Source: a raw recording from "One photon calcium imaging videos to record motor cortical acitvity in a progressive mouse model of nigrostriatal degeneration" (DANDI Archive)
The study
The authors image calcium in excitatory neurons of primary motor cortex (M1) repeatedly, at several ages, in MitoPark mice, which gradually lose nigrostriatal dopamine neurons, and in control mice, during a reach-to-grasp task.

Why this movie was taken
It is one of many recordings collected to compare genotypes and ages; this excerpt was not chosen for its content. It shows control mouse ncb2061 at the 14-week age point, freely moving; reach times are not given. Viral CaMKII-GCaMP6f (brighter as calcium rises when a neuron fires) was imaged through an implanted prism lens with a head-mounted one-photon microscope; cells are listed as layer 5 corticospinal neurons, seen from the side. Left: fluorescence at fixed contrast, with out-of-focus glow; any blood vessels look dark. Right: same field, local dF/F change with field-wide changes subtracted, zeroed at each pixel's 25th percentile in the clip (black -0.5%, white +5.8%); vessel edges can also show there through motion or width changes. Recorded at 20 Hz; 7 raw frames are averaged per frame (0.35 s), 171 frames, 0 to 59.45 s, from the middle of a longer session. No motion or bleaching correction was applied for this clip. Scale not recorded; orientation may be rotated or mirrored.

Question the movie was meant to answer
Which spots in the M1 field change in calcium signal during the session, when, and how are these changes distributed in space and time?

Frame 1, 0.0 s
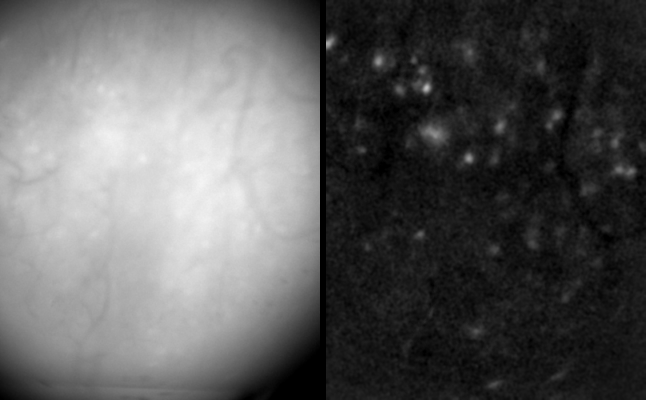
Corticospinal neurons of M1 layer 5 send axons to the spinal cord and help drive the forelimb. Their tall apical dendrites gather cortical and thalamic input, and midbrain dopamine reaches them both directly in cortex and indirectly through basal ganglia loops. When such a cell fires, calcium enters through voltage-gated channels and GCaMP6f brightens within tens to hundreds of milliseconds, then fades over roughly a second or less after a brief burst, so each 0.35 s frame pools many possible spikes. This control mouse has its dopamine supply intact, and the clip asks which cells become active, and whether together or in turn.

The population is already partly active: a few dozen compact, soma-sized spots stand above their own low level, while most of the field stays near baseline. The active spots are denser in the upper half, including a tight cluster at upper left and pairs beside the vessel on the right. A broader, blurred patch near the cluster is probably an out-of-focus cell or several overlapping cells with neuropil. The few elongated signals near the lower edge could be dendrites or tissue movement. One frame cannot separate rising from decaying transients, and no behaviour can be assigned.

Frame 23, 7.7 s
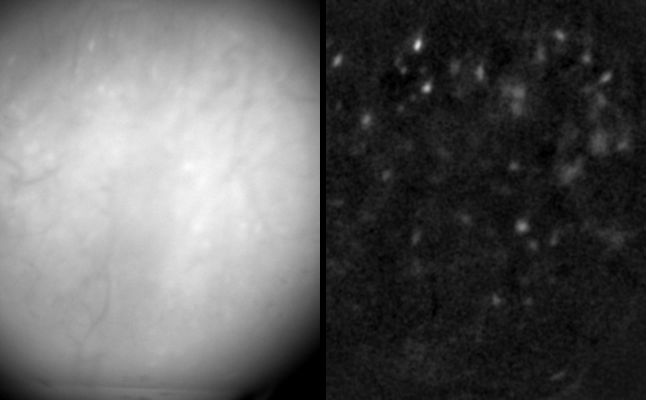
One corticospinal neuron near mid-field fires strongly and then winds down, while activity elsewhere passes between different cells. Its soma, near baseline at 0 s, is intensely bright by 1.4 s and still so at 2.4 s, then dims step by step to a faint spot by 7.7 s. That is slower than GCaMP6f decay after one brief burst, so the cell probably kept firing at a falling rate. At the peak, a tapering process lights up from the soma toward the top of the field. A second, upper-left neuron flares at 1.8 to 2.1 s with a similar process pointing the same way, then fades within about a second. These are probably apical dendrites, which would place the pia on that side; their calcium could come from back-propagating spikes or dendritic calcium spikes, which 0.35 s frames cannot separate.

A neighbour just below the mid-field soma joins around 3.8 s, with two cells farther down, as the first declines. The upper-left cluster is active twice, near 0.7 s and most strongly at 4.6 to 4.9 s, but mostly through different cells: three that start the clip have dropped out, three others have replaced them, and at least one takes part both times. The earlier blurred patch has faded, and by 7.7 s a largely different set is active. This looks like staggered recruitment rather than one synchronous event.

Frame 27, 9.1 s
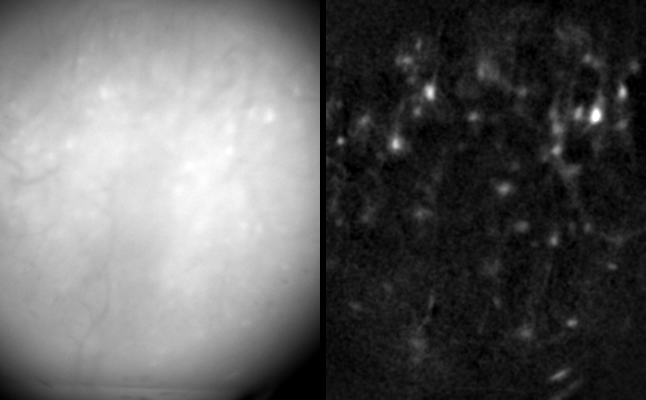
Several corticospinal neurons on both sides of the field now ramp up together, so recruitment is more overlapping here than over the preceding seconds. A soma beside the right-hand vessel starts to rise by 8.4 s and is the brightest cell by 9.1 s, with a weaker neighbour next to it. Over the same second, a cell in the upper-left cluster and another below it brighten, and a mid-field cell follows last. The growth over successive frames suggests continued spiking rather than one brief burst, while several cells active at 7.7 s fade. Shared cortical or thalamic input could drive this overlap, but that is a guess. Faint processes above the brightest somata fit the apical-dendrite orientation proposed earlier.

The tissue probably also shifts: light-dark lines appear along the lower-left vessel. The long curved signal on the right, clear by 8.4 s and fading by 9.1 s, may be a vessel edge rather than neuronal calcium. The brightest somata also stand out in the raw fluorescence, which supports real calcium rises.

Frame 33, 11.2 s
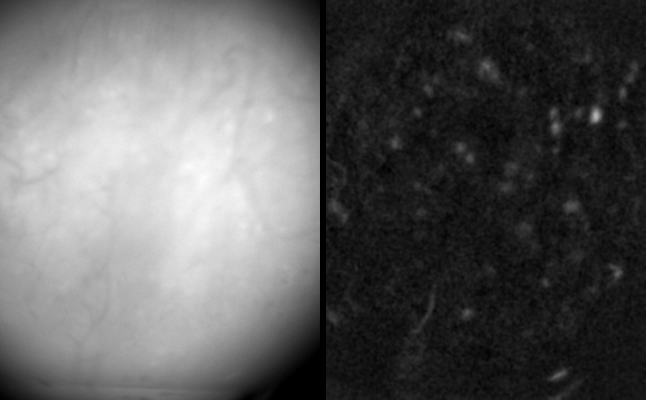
The overlapping burst of corticospinal activity winds down, with cells dropping out at different rates. The upper-left neurons lose most of their signal between 9.1 and 10.1 s. The brightest soma, by the right-hand vessel, stays intense until about 10.1 s and is still the strongest cell at 11.2 s. A short column of somata beside it peaks later, around 9.4 to 9.8 s, then fades. The slow fall in these cells suggests spiking tapered off rather than stopped at once, although calcium clearance after strong firing also contributes.

A few neurons join as the others decline: a mid-field pair appears one after the other at 10.1 and 10.5 s, and a cell to its lower right peaks near 10.5 s. They are weaker, so by 11.2 s the population is nearly quiet. Background glow also dims, perhaps from falling out-of-focus neuropil calcium, though blood flow could contribute.

The streak near the lower edge peaks at 9.8 s and loses only about a quarter of its signal by 11.2 s. The field hardly moves over these seconds, so sideways displacement does not explain it; slow calcium in a process or non-neuronal cell, or a small focus change, remains possible.

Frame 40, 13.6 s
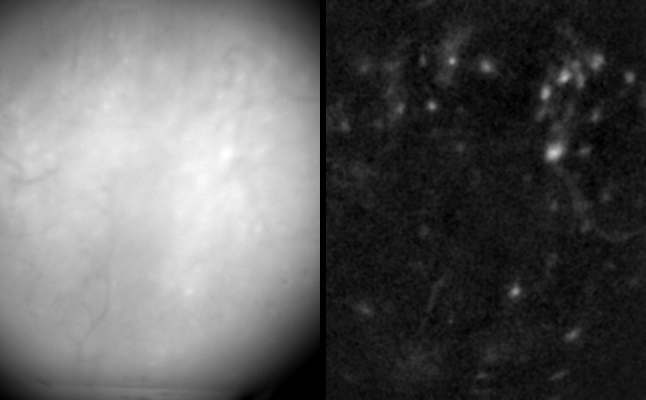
A new group of corticospinal neurons takes over as the earlier burst finishes, and its members start in turn rather than at once. The formerly brightest soma by the right-hand vessel has faded by 12.6 s, and one mid-field cell flares at 11.9 s, then declines. From 12.6 s a soma in the upper right brightens, with a thin process above it at 12.9 s. A cell below it climbs through 13.6 s to become the strongest, while several cells nearer the putative pia join from 13.3 s. Such stepwise growth suggests sustained spiking, and the clustering may reflect shared local input, though overlapping out-of-focus signal could exaggerate it.

Elsewhere, one upper-left cell fades as a neighbour appears, and two isolated lower cells rise while mid-field quiets. The strongest soma and the brighter lower cell also stand out in raw fluorescence, supporting real calcium rises. The returning curved signal below the strongest soma follows a dark vessel, favouring a vessel edge over an axon.

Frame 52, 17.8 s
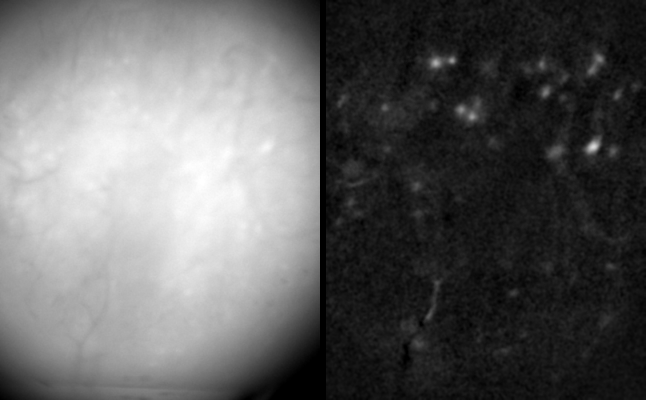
The active group of corticospinal neurons gives way to another, with neighbours peaking in sequence. The strongest soma peaks near 14.3 s, with a broad process running from it toward the putative pia, then fades over about 3 s. That long decline again fits tapering spiking plus calcium clearance. A neuron nearer the pia peaks later, at 15.0 to 16.4 s, alongside an upper mid-field cell that rises from 15.0 s. As that mid-field cell dims, its immediate neighbour brightens until the two match at 17.8 s. A soma beside the fading strongest cell appears at 16.4 s and is now the brightest, also visible in raw fluorescence. Closely spaced cells therefore keep different timing, arguing against a purely shared local drive, though inputs and excitability could both differ.

The lower-left vessel darkens from 15.0 s, most at 15.7 to 16.8 s, with a bright edge alongside. The field as a whole barely shifts over these seconds, so a local change in that vessel, such as widening, is more likely than tissue movement; it does not indicate neuronal silencing.

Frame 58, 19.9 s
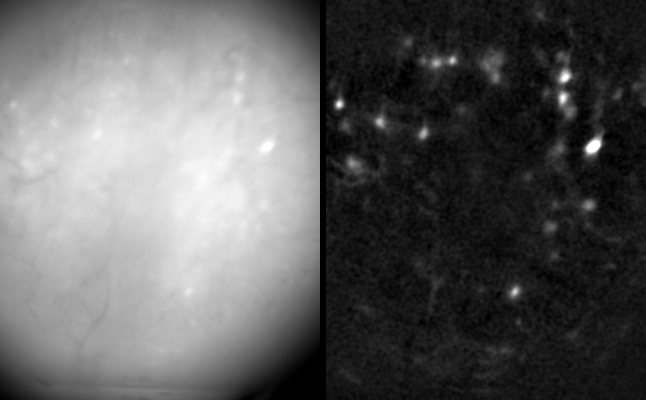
Corticospinal activity passes through a brief lull, then builds into another overlapping burst, again spread across both sides of the field. The mid-field pair fades and the strongest soma loses about a third of its signal by 18.5 s. That soma then climbs from 18.9 s to saturate the display by 19.2 s, with a faint process toward the putative pia, suggesting renewed, sustained spiking rather than decay of its earlier transient.

Others join in steps: two neighbours above it and an isolated lower cell from 18.9 s, left-side cells from 19.2 to 19.6 s, and further cells in the right-hand column by 19.9 s. Shared input reaching cells with different thresholds could explain this spread, though that is a guess. The strongest cells also stand out in raw fluorescence. In the top row, the leftmost of three neighbours leads at 18.9 s but the other two by 19.9 s, so adjacent cells still differ in timing.

The lower-left vessel's dark segment disappears by 18.5 s and its bright edge then fades, consistent with a reversible width change.

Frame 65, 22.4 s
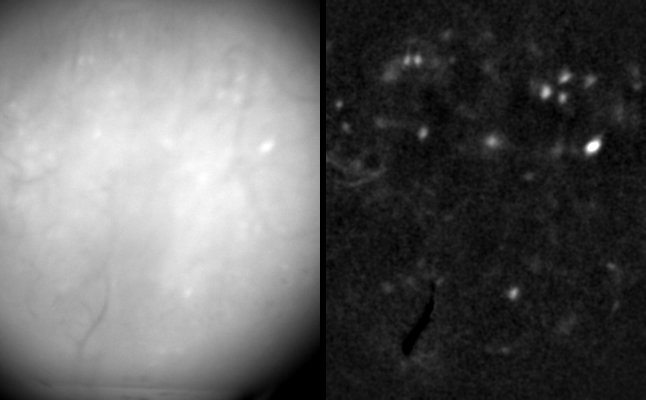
The overlapping corticospinal burst peaks and then unravels, leaving a few persistent neurons and some late joiners. Two somata beside the right-hand vessel are strongest near 20.3 s, with a thin process running from the upper one toward the putative pia, then fade stepwise. The left-side cells, the top row and the lower cells of the right-hand column weaken by 21.7 to 22.0 s. The strongest soma still saturates the display at 22.4 s, so it probably keeps spiking, although saturation hides any modest decline.

A neighbour of the fading pair rises from 20.6 s and peaks near 21.7 s. A mid-field cell then climbs from 21.7 s, and two adjacent cells at the left end of the top row appear at 22.4 s. New cells thus become active as others stop, so the population does not simply fall silent.

The right-hand vessel's long bright outline peaks near 21.0 s and fades, while the lower-left vessel darkens from 20.3 s and stays dark. This mismatch, with little overall shift of the field, suggests local width changes rather than tissue movement alone.

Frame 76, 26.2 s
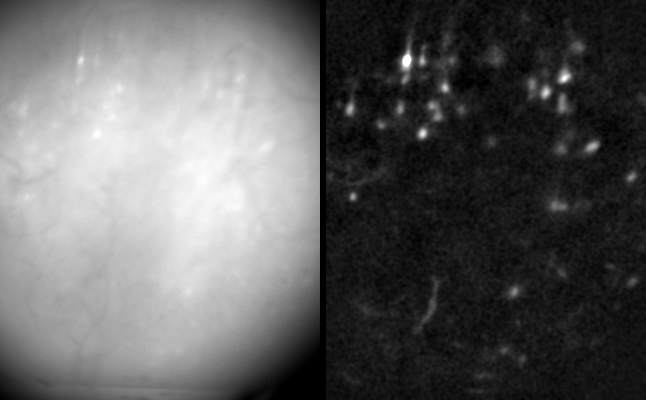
The active set of corticospinal neurons spreads from the right side toward the upper left, first through a few strong cells and then through a near-simultaneous local group. The long-saturated right-hand soma weakens from about 24.2 s, so its sustained spiking is probably tapering off. Meanwhile the upper-right cell that peaked near 21.7 s fires again and more strongly, from 23.4 to 24.5 s, so the right side is not yet silent. By 24.2 s an isolated left-side cell and an upper-left neuron have also flared. The isolated cell fades by 25.5 s, while the upper-left neuron stays intense until about 24.8 s.

The leftmost top-row cell brightens at 23.8 s, dips, then saturates the display by 26.2 s, with a process toward the putative pia and a clear raw-fluorescence rise. This suggests two bouts of firing. Its neighbour just below peaks between them, near 25.2 s, and fades, so close cells still keep separate timing. Between 25.5 and 26.2 s, several somata between these cells and the upper-left neuron appear or brighten together, which shared local input might explain.

The lower-left vessel's darkening is gone by 23.8 s and the vessel brightens by 26.2 s, consistent with narrowing rather than neuronal firing.

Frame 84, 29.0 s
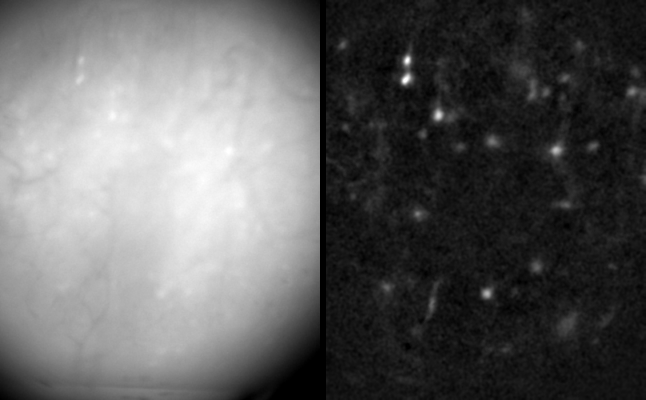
The clustered corticospinal activity breaks up: a few neurons near the putative pia keep firing strongly while new cells switch on more sparsely and deeper. One weak member of the upper-left group surges by 27.3 s, with a long process toward the putative pia that fits its apical dendrite, and stays bright to 28.7 s before easing. Its groupmates fade meanwhile, so their shared onset did not become shared sustained firing.

The leftmost top-row cell declines slowly from 26.2 s. The neighbour just below it rises at 28.0 s and is intense by 28.7 s, again out of phase; both stand out in raw fluorescence. In the upper-right group, two cells are strongest near 26.6 s and a third near 27.6 s, then all fade. By 28.7 s several separated mid-field and lower cells are active together, perhaps through common input.

At 27.6 s, fine lines beside left-hand vessels suggest brief tissue movement. The lower-left vessel's bright edge weakens by 29.0 s, with no clear link to somatic firing.

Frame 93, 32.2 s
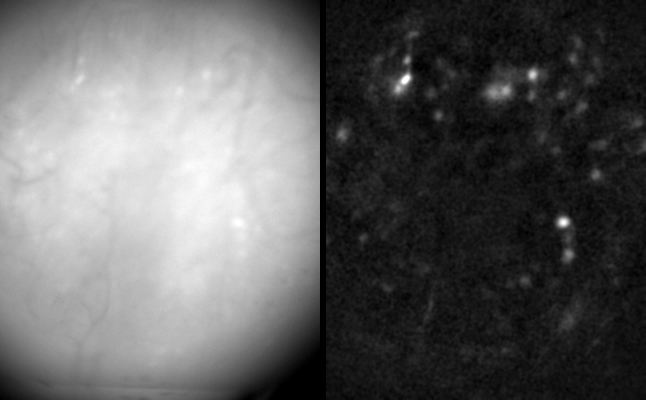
The scattered corticospinal activity winds down, and after a short low two separate groups start firing: one near the putative pia and one deeper beside the right-hand vessel. From 29.0 s the mid-field and lower somata fade stepwise, while two left-side cells flare together at 30.1 s and dim by 30.8 s, so their firing was probably brief.

In the deeper right-hand pair, the lower cell leads at 31.1 s, but the upper one saturates the display by 32.2 s as its partner weakens. Near the putative pia, a diffuse glow at 31.5 s gives way to two adjoining bright cores, probably neighbouring cells plus out-of-focus signal. In the top-left pair, the lower cell drops by 30.1 s and refires strongly by 32.2 s with a spot touching it, while the upper cell declines slowly. Repeated bouts in one cell but not its neighbour again suggest cell-specific drive.

Fine lines beside the left-hand vessels at 29.4 and 30.8 s suggest tissue movement.

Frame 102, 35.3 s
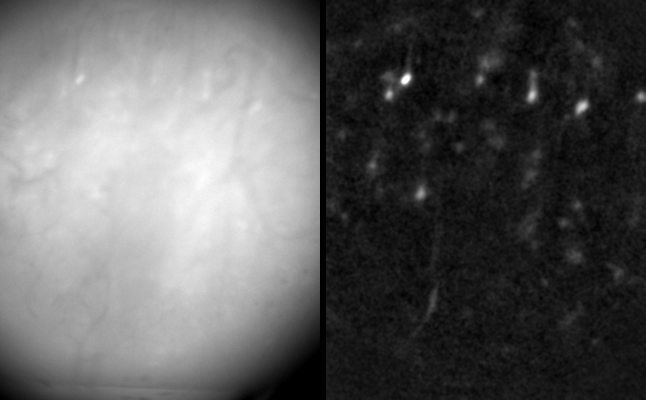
The corticospinal population quiets, then begins another overlapping burst, mostly in cells nearer the putative pia. Through 33.6 s most active somata dim, while the deeper soma beside the right-hand vessel dips at 32.9 s, brightens again almost to its earlier peak at 33.6 s, then falls to about half by 34.3 s. It therefore probably fired a second time while its weaker partner went on fading.

The top-left group restarts in sequence: a cell below and beside the previously dominant soma leads at 34.3 s, then that soma refires and saturates the display by 35.3 s, with a thin process toward the putative pia. This is its fourth bout since 25 s, again out of step with its neighbours. In the upper right, signal shifts from one soma to another directly below it; the vertical streak joining them may be the lower cell's apical dendrite overlapping the upper cell. From 35.0 s a right-hand soma, and then an isolated left-side cell, climb together, perhaps through shared input.

The bright line growing from 34.3 s follows the lower-left vessel, fitting narrowing or tissue shift rather than axonal calcium.

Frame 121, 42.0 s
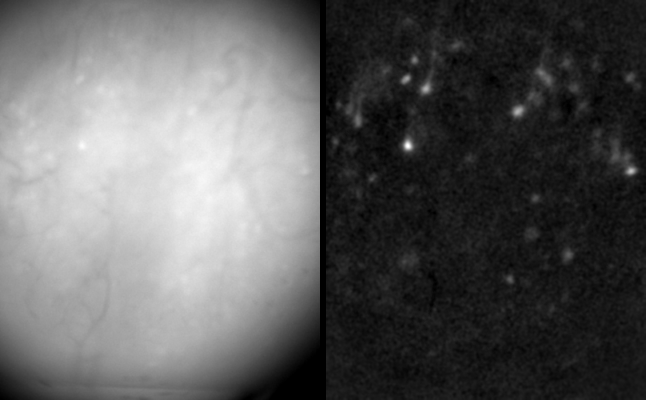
One corticospinal neuron near the putative pia keeps firing while the population around it repeatedly changes. The top-left soma stays at or near display saturation from 35.3 to 39.9 s, far longer than a brief-burst transient, then falls to about half by 42.0 s. Raw fluorescence, which is not saturated there, peaks near 35.7, 37.1 and 38.8 s, so the cell probably fired in repeated bouts rather than at a constant rate. A smaller soma just above and beside it flares at 36.4 to 36.8 s, fades by 39.9 s and returns at 40.9 s as the dominant cell declines.

The burst reaches scattered deeper cells on both sides by 36.4 to 37.4 s, then thins to one of the clip's quietest moments near 39.9 s; a left-side cell flares alone at 38.8 s during this decline. In the upper right, two adjacent cells peak out of step, and one, bright at 37.4 s, refires at 42.0 s. Deeper right-hand cells rise at 40.9 s and ease, while another isolated left-side soma peaks at 41.6 s and is the strongest cell at 42.0 s, clear in raw fluorescence. A cell below the top-left pair lights up with a probable apical dendrite.

The lower-left vessel alternates bright and dark within about a second. Spontaneous vasomotion in awake mice is slower, peaking near 0.1 Hz [PMC12361817], which favours tissue movement here.

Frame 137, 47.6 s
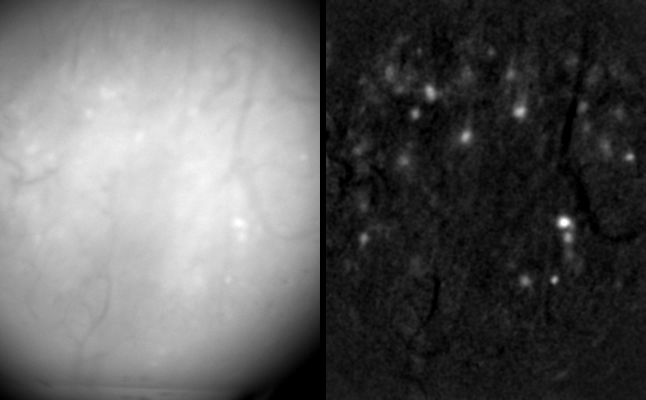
Strong corticospinal firing passes through the upper right and the far right, then a deeper group takes over. The isolated left-side cell that was strongest at 42.0 s fades by 43.0 s and is faint by 44.8 s. The upper-right soma climbs as it falls and stays intense to 46.5 s, with a further peak near 44.8 s, too long for one brief burst, then eases by 47.6 s. A far-right soma jumps from near baseline to one of the brightest cells between 44.1 and 44.8 s, then decays over about 2 s, more like a single strong burst. The cell below the top-left pair peaks twice, near 42.5 and 44.0 s, and then weakens.

Deeper, one cell flashes at 43.0 s and is faint by 43.7 s. Two others build to a peak at 46.5 s and fade. By 47.6 s, a soma beside the right-hand vessel saturates the display and stands out in raw fluorescence. It lies where the stronger cell of the 32 s pair did and is probably that cell recruited again. The weaker spot below it is closer than the earlier partner, which stays dim, so it is probably a different neuron. A mid-field cell also appears, with a short process toward the putative pia.

The right-hand vessel darkens at 43.0, 44.8 and 46.5 s, easing between, and most vessels are dark at 47.6 s. That repeated change suggests motion or refocusing, which could also sharpen some somata, although dilation may contribute.

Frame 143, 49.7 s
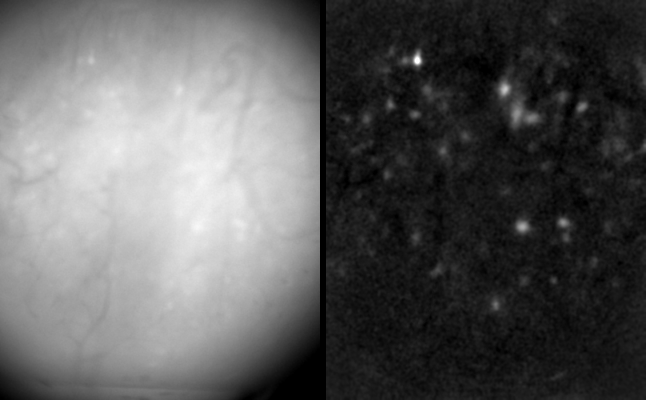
Corticospinal firing moves back toward the putative pia as the deeper right-hand cells wind down. The brighter deep soma stays near display saturation until about 48.3 s, then dims step by step to a moderate level by 49.7 s, fitting tapering spiking plus calcium clearance. As it fades, a nearby soma that was barely visible before 49.3 s rises and overtakes it, so the local group does not switch off together.

Near the putative pia, a top-left soma appears by 48.6 s and is intense by 49.3 s, clear in raw fluorescence. It is not the cell that fired for so long from 35 s, which stays at baseline, but the smaller neighbour just above and beside it that flared near 36.8 and 41.3 s. The same spot therefore holds neurons that are recruited separately. In the upper mid-field, one soma fades while the cell above it builds, and two blurred signals follow beside the fading soma at 49.7 s, probably overlapping cells.

The right-hand vessel's darkness fluctuates and largely clears by 49.7 s, while the deep soma fades steadily, so refocusing alone is unlikely to explain that decline.

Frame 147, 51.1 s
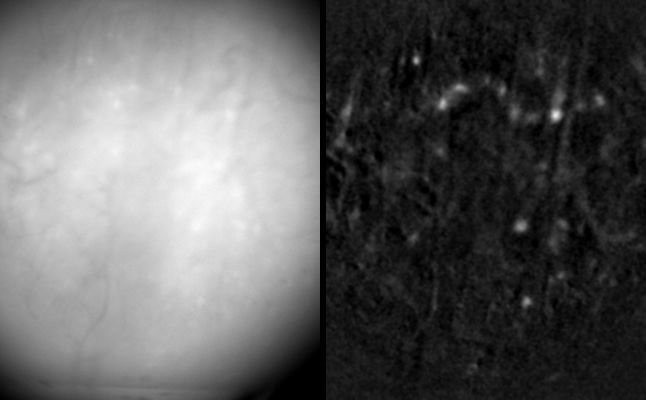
Firing near the putative pia shifts from one set of corticospinal neurons to others close by, with some overlap. The top-left soma stays intense through 50.0 s, then dims. In the upper mid-field, the two blurred cells strengthen at 50.0 s and fade with the cell above them, while a soma just beyond them, beside the right-hand vessel, climbs from 50.0 s to become the strongest by 50.7 to 51.1 s. A broad, weaker signal extends from it toward the putative pia. It could include this cell's apical dendrite, but it overlies the place of one of the two somata that fired here near 20.3 s, so a second cell may already be rising. To the left, one soma builds from 50.4 s and an adjoining cell follows at 50.7 s. The strongest soma and the first of these stand out in raw fluorescence, supporting real calcium rises.

Deeper, the right-hand pair keeps fading but the soma that overtook it holds nearly steady, suggesting continued firing. One lower cell fades as its neighbour lights up at 50.4 s.

At 51.1 s, paired light-dark lines along many vessels mark a sideways tissue shift, which may also sharpen the arc formed by the two left cells.

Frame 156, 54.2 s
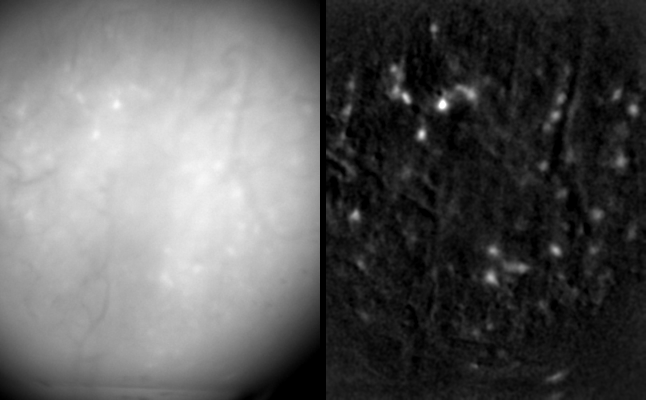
Corticospinal firing shifts from the right toward the upper left, then widens into another overlapping burst. Beside the right-hand vessel, the strongest soma gains a bright partner just above it at 51.8 s; both are intense through 52.5 s and dim by 54.2 s. They lie where two somata fired separately near 9.8 and 20.3 s, so these neurons can combine with different companions. A far-right soma also flares at 51.8 to 52.1 s and then declines slowly.

In the upper left, the first soma of the arc dims to 52.5 s, then refires and saturates by 53.9 s, while a cell below it climbs from 52.5 s, at the position of the upper-left neuron that was strong near 24 s. Both stand out in raw fluorescence.

Deeper, the long-active soma fades as a neighbour peaks near 52.5 s, with a halo suggesting out-of-focus signal. By 53.9 to 54.2 s, several separate cells have joined on both sides, perhaps through common input.

The tissue itself slides sideways from about 51.8 s, most at 52.5 to 52.8 s, and remains partly displaced at 54.2 s. This explains the paired lines beside vessels, but the arc and the burst persist after realignment, so they are not made by movement. The streak returning near the lower edge also grows slowly and does not match the displacement, so its source stays open.

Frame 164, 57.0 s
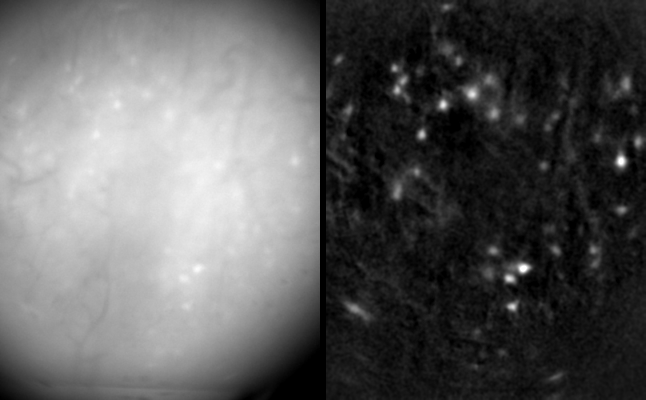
The corticospinal burst continues as local groups with different timing, one deep and the others nearer the putative pia. In the deep group, one soma fades by 55.3 s as two adjoining cells brighten from what had been an elongated blur, so that blur was probably overlapping cells. Both are intense at 55.6 to 56.0 s and clear in raw fluorescence; one then eases while the other stays near saturation and a third cell appears below by 56.7 s.

In the upper-left cluster, three cells peak together at 55.6 to 56.0 s and then dim, while a fourth has already peaked near 54.6 s. One of the three lies where the long-firing cell of 35 to 40 s did, so that neuron has probably been recruited again, this time briefly. The arc's first soma weakens gradually, while a soma farther along it climbs from 56.7 s, with fainter neighbours following. The arc is therefore at least partly a chain of separate cells, whose staggered timing argues against one shared signal. A far-right soma dips by 56.0 s and refires strongly from 56.7 s.

A blurred left-side patch grows slowly, probably out-of-focus cells or neuropil. The lower-left elongated signal also grows from 55.3 s, while the tissue drifts slowly back, so movement accounts for little of it; it could be slow calcium in a cell or dendrite.

